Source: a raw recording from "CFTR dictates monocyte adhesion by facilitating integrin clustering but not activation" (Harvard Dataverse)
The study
The authors ask how CFTR, the channel mutated in cystic fibrosis, bears on monocyte adhesion and on the integrins that mediate it. Flow-chamber movies were recorded on three days, with or without the chemokine CCL2 and with 0, 10 or 50 µM CFTR inhibitor.

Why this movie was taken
It is one of several fields of the CCL2, no-inhibitor condition, recorded for comparison with the other conditions. 'Adherence' names the assay, not the behaviour of each cell. The monocytes' source is not recorded (other folders use human blood monocytes). The paper describes a coating of P-selectin and ICAM-1. Shear stress and time since flow began are unknown; no addition during the movie is recorded. Transmitted light with DIC-like relief, single panel; nothing is fluorescent and integrins are not labelled, so their clustering or activation cannot be seen. Dark bands at top or bottom appear to be channel walls. Flow runs right to left (inferred). 512 x 512 px, about 0.97 µm per pixel (inferred); 30 raw frames, 0.1 s apart (inferred), 0 to 2.9 s, fixed contrast, no registration. Cell density differs between fields.

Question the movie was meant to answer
With CCL2 and no inhibitor, how do monocytes in this field behave under flow: which stay in place, and which move, and how?

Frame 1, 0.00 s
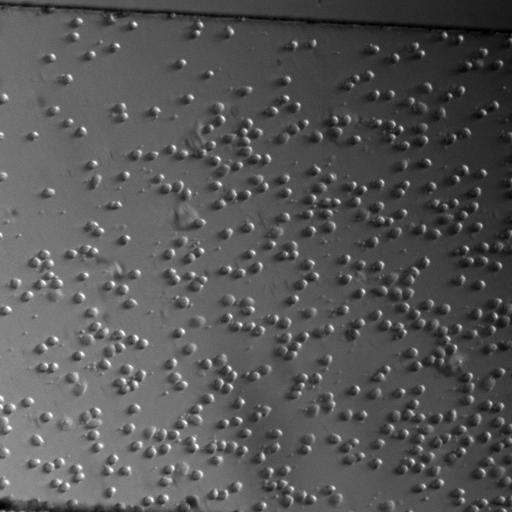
Monocytes have settled on a flow-chamber floor that stands in for inflamed endothelium, reportedly coated with P-selectin and ICAM-1. In work on other leukocytes and vessels, PSGL-1 on the cell forms brief catch bonds with P-selectin, so the cell tethers and rolls. CCL2 then signals through CCR2 and Gi, and within about a second talin and kindlin can switch β2 integrins such as LFA-1 into the extended, high-affinity state that grips ICAM-1 and arrests the cell against shear. Chemokine signalling also gathers the integrins into clusters, and it is this clustering, not activation, that is reported to fail in CFTR-deficient monocytes (PMC13685610). The study asks how CFTR bears on this adhesion. Here no inhibitor is present, so any CFTR these cells carry should be free to act.

Several hundred cells already occupy the surface, more densely on the presumed upstream side, so accumulation began before the movie. Most are compact and round, roughly 10 µm across, with little sign of the spreading or polarity that usually follows firm arrest. Some look broader and fainter, either because they have begun to flatten or because they lie slightly out of focus. Many sit in pairs or short chains, perhaps because held cells capture passing ones, though crowding alone could do this. One frame cannot separate arrested cells from slow rollers or cells merely resting there; displacement over the next three seconds will.

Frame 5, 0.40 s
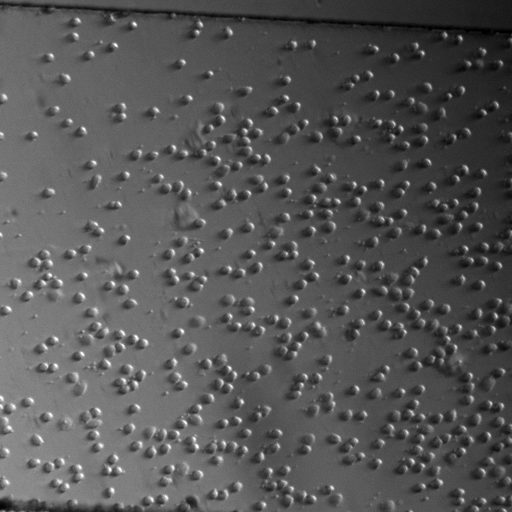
Flow is acting on these cells, yet about 95% stay within 1 µm of their starting place, so most are bonded to the surface or at least pausing far longer than a drifting cell would. That does not yet prove integrin arrest: 0.4 s is short enough for a cluster of P-selectin bonds to hold a cell between steps.

A few cells do move, all toward the presumed downstream side, which supports the inferred flow direction. The upstream member of a mid-field pair slides about 8 µm by 0.2 s, peaking near 50 µm/s as it meets its partner, and then keeps sliding along the partner at half that speed. Probably its bonds failed; contact or renewed bonds slow it without stopping it. Near the lower wall another cell advances about 8 µm toward its neighbour, and several sparse cells near the upper wall creep 1–2 µm, perhaps slow rolling.

One monocyte is lost outright. The upstream member of a short downstream chain lets go at about 0.2 s, is caught some 30 µm on beside another held cell at 0.3 s, and is gone by 0.4 s, so its second hold lasted only about 0.1 s before the flow took it.

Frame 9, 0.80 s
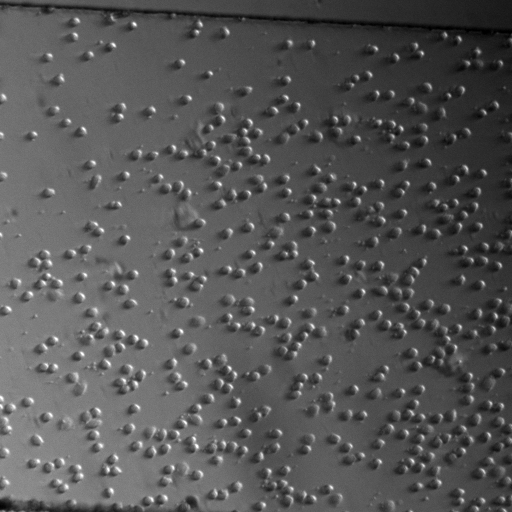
Most monocytes still hold their places, which lengthens the pause without yet separating integrin arrest from selectin bonds that outlast these frames. The movers include a slow class. Sparse cells toward the upper wall typically advance about 1 µm downstream in 0.4 s, roughly 2 µm/s, and only a handful cover 3–6 µm, staying round and on the surface. This fits PSGL-1 rolling on P-selectin, with bonds breaking at the rear as new ones form in front, whereas a freely drifting cell would probably have travelled much farther. Close neighbours barely move, so bonding probably differs between cells more than shear does.

Holds also fail abruptly. In the crowded upstream region one member of a tight group lets go, is smeared along the flow at 0.7 s and is caught about 20 µm downstream against other held cells by 0.8 s, while the cells it left stay put. In the lower half of the field the upstream member of a pair vanishes between 0.5 and 0.6 s and its partner remains, so that cell was probably released into the flow.

The mid-field cell sliding past its partner covers a further 7 µm, slowing steadily from about 25 to 15 µm/s as it nears a chain just downstream. The partner holds. Contact with held cells or fresh surface bonds could each have braked it.

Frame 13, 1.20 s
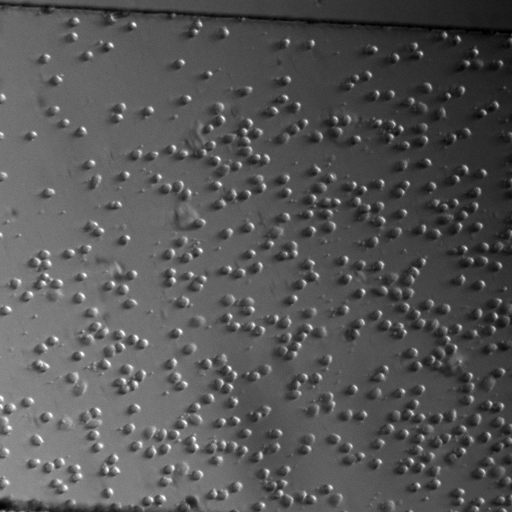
Adhesion is still uneven from cell to cell. Between 80 and 85% of the monocytes have now stayed within 1 µm of their starting place for 1.2 s against flow that carries others along, so their bonds are either firm or renewed faster than they fail. Integrin arrest explains this well, but stable selectin tethering is not excluded.

The slow movers toward the upper wall mostly gain less than 1.5 µm, about 1–3 µm/s. The fastest of them, which covered 4–6 µm in the previous interval, gain only about 2 µm in this one, so a cell's rolling speed fluctuates as its bond number changes. CCL2 has not brought all cells to rest, perhaps because β2-integrin activation varies between cells.

Two releases are abrupt. In a pair in the sparse lower downstream area, the upstream cell, which had shown no measurable creep, lurches nearly a cell diameter by 0.9 s, some 90 µm/s, onto its partner, and the two remain overlapped through 1.2 s while the partner barely shifts. Near the lower wall another cell slips about 10 µm past its neighbours at 1.1–1.2 s. Probably the last load-bearing bonds broke in each. In the pair the held cell stopped the mover, so this halt reflects contact with a neighbour and need not mean integrin activation.

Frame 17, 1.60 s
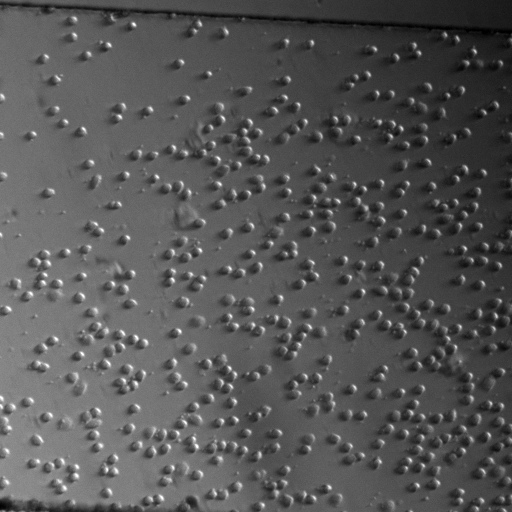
One monocyte now shows a complete stop-and-go step. In the open mid-field, a round cell stays nearly in place through 1.4 s, then jumps about 13 µm downstream and is parked again at 1.6 s. At 1.5 s it appears faintly at both its old and new positions, so the jump took no more than about 0.1–0.2 s. It halts with no neighbour touching it, unlike the lurches onto partners, so new bonds to the surface probably caught it. The hold it lost was never quite firm: it had been creeping at about 1 µm/s, whereas the stationary majority shows no measurable creep. A weak, slowly renewed set of selectin bonds, perhaps with little integrin help, would both creep and fail together.

Near the lower wall another slow creeper is smeared along the flow at 1.6 s, probably caught in a similar release. Cells toward the upper wall typically gain about 0.5–1.5 µm in 0.4 s, consistent with continued slow rolling. About four cells in five still hold their places, so these probably have more or stronger bonds, and integrin arrest remains plausible but unproven.

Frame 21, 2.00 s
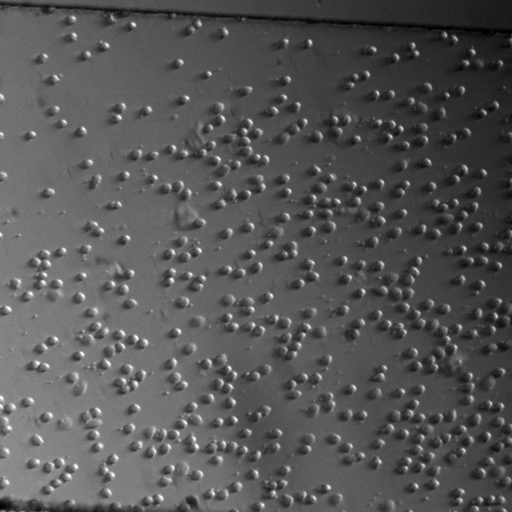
Monocytes keep trading one short-lived hold for another. The round mid-field cell that stepped in the last interval is smeared along the flow at 1.7 s and parked about 8 µm farther downstream by 1.8 s, then moves only about 2 µm more. With no neighbour to stop it, new surface bonds probably did, perhaps P-selectin first; 0.2 s near rest cannot show integrin arrest. The cell smeared near the lower wall at 1.6 s is also held again, by about 1.8 s.

In a loose downstream group near that wall, two cells step about 7 and 13 µm while close neighbours stay put, so bond failure is a matter of individual cells, not a surge that dislodges all. Both had been creeping before they let go, as the mid-field stepper had, so creep may mark a hold close to failure. At the upstream end of the same wall two more cells step on within 0.1–0.2 s. A cell in the crowded upstream region, the one that hopped there at 0.7 s, edges past held cells and is smeared at 2.0 s, still moving.

Toward the upper wall, slow rollers gain another 0.5–2 µm. The stationary majority has now held for 2 s, consistent with integrin arrest but still not proof of it.

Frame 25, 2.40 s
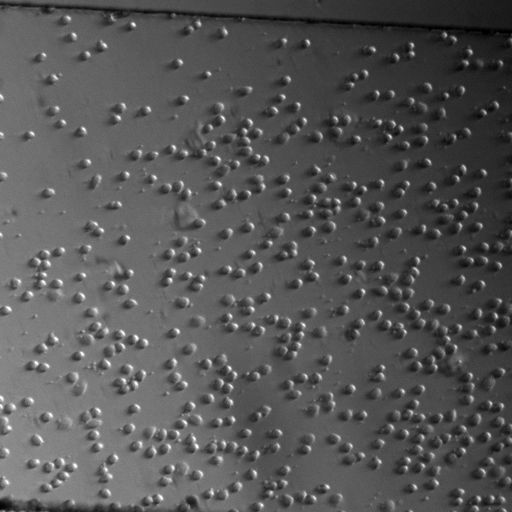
Contact with held neighbours braked two moving monocytes in this interval. The cell that was still smeared in the crowded upstream region stops against held cells by 2.1 s and stays there through 2.4 s with only slight creep. In the mid-field, the cell that had slid past its partner in the first second, and then lingered just upstream of a chain, is blurred along the flow at 2.2 s and by 2.3 s has closed about 4 µm onto the chain, which scarcely shifts. Those neighbours must be anchored well enough to bear the contact; whether the arrivals have formed their own bonds to the surface cannot be told. That one cell can slide, linger for over a second and slide again suggests a hold that is renewed but never secured.

Slow rolling goes on, with sparse cells near the upper wall mostly gaining about 0.5–1.5 µm (1–4 µm/s) and a few covering 3–5 µm. Some mid-field and lower cells creep 1–3 µm too. Slow rolling is therefore not confined to the edge; indeed most of the moving cells lie elsewhere, where they are simply outnumbered by held ones. About 80% of cells have now held for 2.4 s. Stable bonds, probably involving activated β2 integrins, would explain this, but selectin bonds alone remain possible.

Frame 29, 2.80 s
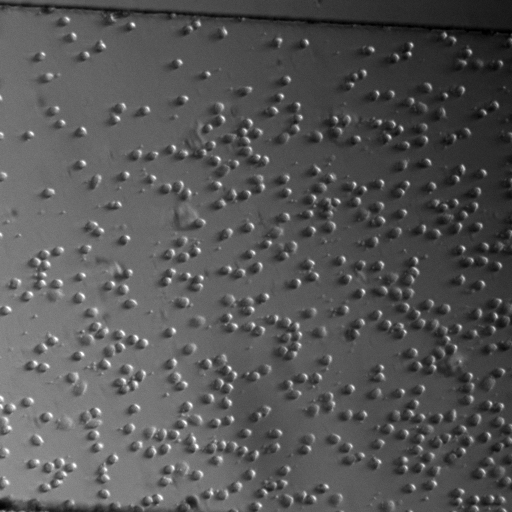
Slow rolling continues beside stable adhesion. Sparse monocytes toward the upper wall and in the mid-field typically advance about 1 µm downstream in 0.4 s, roughly 2 µm/s, while a few cover 3–5 µm, without rounding up or spreading, as expected if P-selectin bonds keep forming and breaking under each cell.

In the crowded upstream region, the cell that stopped there at 2.1 s stays nearly still until 2.6 s, then slides on and wedges between neighbours that hold. The mid-field cell resting on its chain likewise slides about 5 µm farther into its clump. Another mid-field clump loses its order at 2.8 s as one member slips, blurred, past its partners; it had crept only about 1 µm in the preceding 2.7 s. Probably the slipping cells' bonds failed while their neighbours' did not, so being in a clump does not guarantee a hold, and neither does a long period of near-rest.

Across 2.8 s, then, about four cells in five stay put, while a minority roll, step or slip into neighbours. CCL2-driven β2-integrin arrest is the likeliest explanation for the majority, but integrins are unlabelled here, and CFTR's part cannot be judged without fields given both CCL2 and inhibitor.

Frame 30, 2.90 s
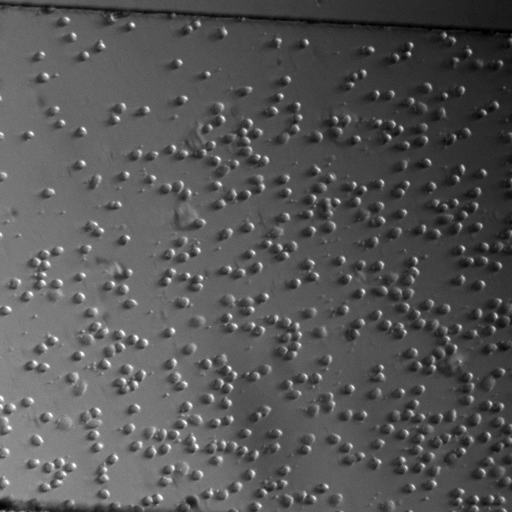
Brief slips are ending in new holds within about 0.1 s, while nearly all the other monocytes stay put. The cell that was blurred at 2.8 s in the mid-field clump is now sharp, about 15 µm from where it started, just downstream of two partners and close to a third. It has passed from the upstream to the downstream side of its clump and been caught again there, by contact, new surface bonds or both.

Near the upper wall, an upstream monocyte that had crept at only about 1–2 µm/s until 2.4 s advances about 7 µm in this single frame, some 70 µm/s, well above slow rolling. A sparse cell farther downstream, smeared at 2.8 s, is round again about 4 µm on. Brief loss of most P-selectin bonds, then renewed tethering, would explain both, though the movie ends too soon to show whether these holds last.

By the end, adhesion is mixed: about 80% of cells lie within 1 µm of where they began, with a minority rolling or stepping. Rest lasting 2.9 s fits integrin arrest, but only longer records or integrin blockade could establish it.

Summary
Monocytes resist flow through bonds that form and break under each cell. In other work, P-selectin supports tethering and rolling, while CCL2 signalling can activate and cluster β2 integrins that grip ICAM-1 and arrest the cell. Here well over four hundred mostly round cells were already on the surface at 0 s, and about 80% stayed within 1 µm of their place to 2.9 s. Because they stay put while close neighbours move, the motion is cellular and not field drift.

A minority, almost a fifth, moved downstream, mostly creeping at about 1–5 µm/s (median near 2), which fits selectin rolling. About six in ten cells near the upper wall moved, against one in seven elsewhere. Others slipped within 0.1–0.2 s: one hopped about 20 µm by 0.8 s, one lurched onto its partner by 0.9 s, and one jumped about 13 µm in open space by 1.6 s and stepped again by 1.8 s. Some slips ended on open surface, probably through new bonds. Others ended against held neighbours, as at 2.1 and 2.3 s and within a clump at 2.8–2.9 s. Two cells vanished, at 0.4 and 0.6 s, probably released.

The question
The movie answers it largely. Most monocytes stay in place: 0, 0.8, 1.6, 2.4 and 2.9 s give nearly the same positions for most cells. The same frames show slow advance among sparse cells near the upper wall, and 1.4–1.8 s shows stop-and-go stepping. Slips into neighbours appear at 0.9, 2.3 and 2.8–2.9 s.

Other fields of the same day sharpen the reading. In two further CCL2 fields about 70 and 90% of cells stayed put for 2.9 s, but in two fields without CCL2 only about 15–20% did; most of the rest rolled at a few µm/s. So the stillness here goes with the chemokine, and selectin bonds alone, on what is presumably the same coating, rarely hold a cell this long. Integrin arrest is therefore the likely cause, though integrins are not labelled and only a few fields were compared. CFTR's part cannot be judged, since no CCL2 field with inhibitor was compared.

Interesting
1. Cells that let go had often been creeping first. The mid-field stepper crept about 1 µm/s before its first jump and covered roughly 29 µm in total; another cell crossed about 60 µm of the crowded upstream region in several holds from 0.6 to 2.9 s. Creep may mark cells held by selectins with little integrin help, but one cell lurched after 0.8 s with no measurable creep. I am sure of the steps, less of the cause. Blocking β2 integrins or P-selectin separately during longer, faster recording would separate these.

2. The fifteen broader, fainter cells I checked moved less than about 0.5 µm, whereas the rollers are round. They may have begun to spread after arrest, which would mark firmer adhesion, though focus could mimic their look. I am sure of the stillness and unsure of the spreading. Interference reflection imaging of the contact area, followed by stepped shear, would test it.

3. A small body trails one roller near the upper wall from about 1.3 s, roughly 7 µm behind at 2.4 s and 12 µm at 2.9 s, moving downstream more slowly than the cell, so the gap widens. It could be a platelet or vesicle on a lengthening membrane tether, or merely debris. My confidence is low. Membrane dye and a CD41 label would tell.

